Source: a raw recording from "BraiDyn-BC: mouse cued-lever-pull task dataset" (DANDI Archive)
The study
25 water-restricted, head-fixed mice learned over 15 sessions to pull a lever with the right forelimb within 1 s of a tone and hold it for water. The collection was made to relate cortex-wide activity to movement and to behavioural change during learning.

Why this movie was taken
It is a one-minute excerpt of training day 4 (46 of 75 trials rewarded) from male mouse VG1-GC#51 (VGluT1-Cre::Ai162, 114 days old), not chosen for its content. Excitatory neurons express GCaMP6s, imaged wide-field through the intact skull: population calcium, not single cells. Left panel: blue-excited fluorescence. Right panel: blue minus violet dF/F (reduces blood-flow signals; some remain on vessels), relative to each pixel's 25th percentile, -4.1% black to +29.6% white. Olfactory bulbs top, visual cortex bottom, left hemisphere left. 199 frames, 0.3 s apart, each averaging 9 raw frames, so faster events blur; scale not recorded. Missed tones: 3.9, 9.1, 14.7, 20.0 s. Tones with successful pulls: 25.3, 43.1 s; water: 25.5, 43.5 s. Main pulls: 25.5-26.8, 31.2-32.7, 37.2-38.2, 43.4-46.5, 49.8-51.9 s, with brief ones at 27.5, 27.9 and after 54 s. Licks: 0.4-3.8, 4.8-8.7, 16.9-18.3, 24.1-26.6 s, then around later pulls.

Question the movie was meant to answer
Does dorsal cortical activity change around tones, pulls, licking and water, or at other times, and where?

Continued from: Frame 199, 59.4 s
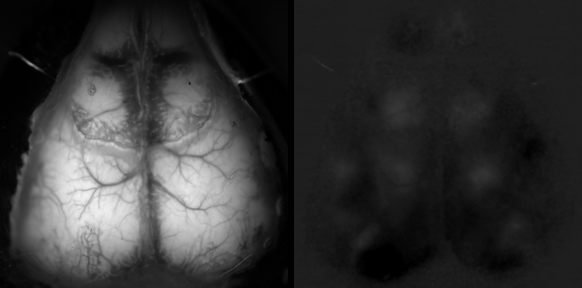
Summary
Excitatory cortical neurons share thalamic, callosal and neuromodulatory inputs, so behaviour and arousal can recruit many areas together; GCaMP6s reports this as slow population calcium. The cortex moved through a few recurring, mostly bilateral patterns. It began broadly active (0.0 s), then alternated between frontal-lateral activity, visual-dominated activity (20.4 s) and quiet. Frontal and lateral, probably face, areas often rose near lick onset (16.8, 24.0 s).

Around pulls from 25.5, 31.2, 37.2 and 43.4 s, these areas were active before or as limb and trunk patches strengthened. Frontal excitation then collapsed while the central patches persisted (29.4 s). The last of these pulls began with central patches low (43.2 s) and lost frontal activity while the lever was still held; the patches rebuilt during the hold and peaked just after it (46.8 s). A brief, near-global activation at 53.4 s preceded a short pull by about half a second, and lateral somatosensory foci were strongly active at 54.9 s, just after that pull. Activity had mostly subsided by 59.4 s.

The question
Partly. Frontal, lateral and limb-trunk areas changed around every main pull, with or without tone and water (25.8, 31.5-33.9, 37.8, 43.5-45.6, 50.7 s), but licking accompanied every main pull, so the two cannot be separated. Across 2 s bins, activity followed the body-load sensor, most closely in probable forelimb cortex (r about 0.7). Lick onset often accompanied frontal-lateral activity (17.1, 24.0 s), but licking did not fix its level. Weaker local patterns also arose with almost no recorded movement (35.1, 41.4, 49.2 s). Missed tones evoked no clear new focus (20.4 s). The movie cannot separate tone, pull and water: they fell within 0.2-0.4 s in just two rewarded trials, and activity was already rising before each tone (24.9, 42.9 s). With few events, 0.3 s averaging and residual blood-flow signal, these are associations, not causes.

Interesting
1. Limb and trunk cortex is about as strong or stronger on the right despite right-forelimb pulls (25.8, 32.4, 37.8 s), and outlasts frontal activity, also before blood-flow correction. This could mean bilateral bracing and postural feedback. Other mice doing this task also respond on both sides, but one is mostly left-larger, so the right lean may belong to this mouse. The observation is fairly secure, the cause uncertain. Test with paw and body tracking, left-forelimb pulls and atlas-aligned sensory mapping.

2. The olfactory bulbs follow frontal cortex late rather than simply opposing it: after 20 s they lag it by about 1.5 s, so they are low as frontal activity starts and high as it ends (30.9, 33.0 s). A lag of 0.9-1.8 s is also present in recordings of three other mice. The bulbs sometimes differ between sides (right low at 9.0 s, left low at 24.0 and 43.2 s). The labelled neurons are probably mitral and tufted cells, so sniffing and unequal nasal airflow are candidates. Confidence is moderate for the pattern, low for the cause. Record airflow in each nostril and block one.

3. Visual cortex surges briefly on its own schedule (2.7, 5.1, 7.5, 10.8, 15.0, 19.8, 53.4 s), sometimes with frontal cortex active and sometimes with it silent. Visual dominance during a frontal collapse (20.4 s) is therefore not a general opposition; most frontal troughs had no strong visual signal. Eye movements, light or local network states are candidates. Confidence is moderate for the independence, low for the cause. Correlate full sessions with pupil, eye position and whisking.

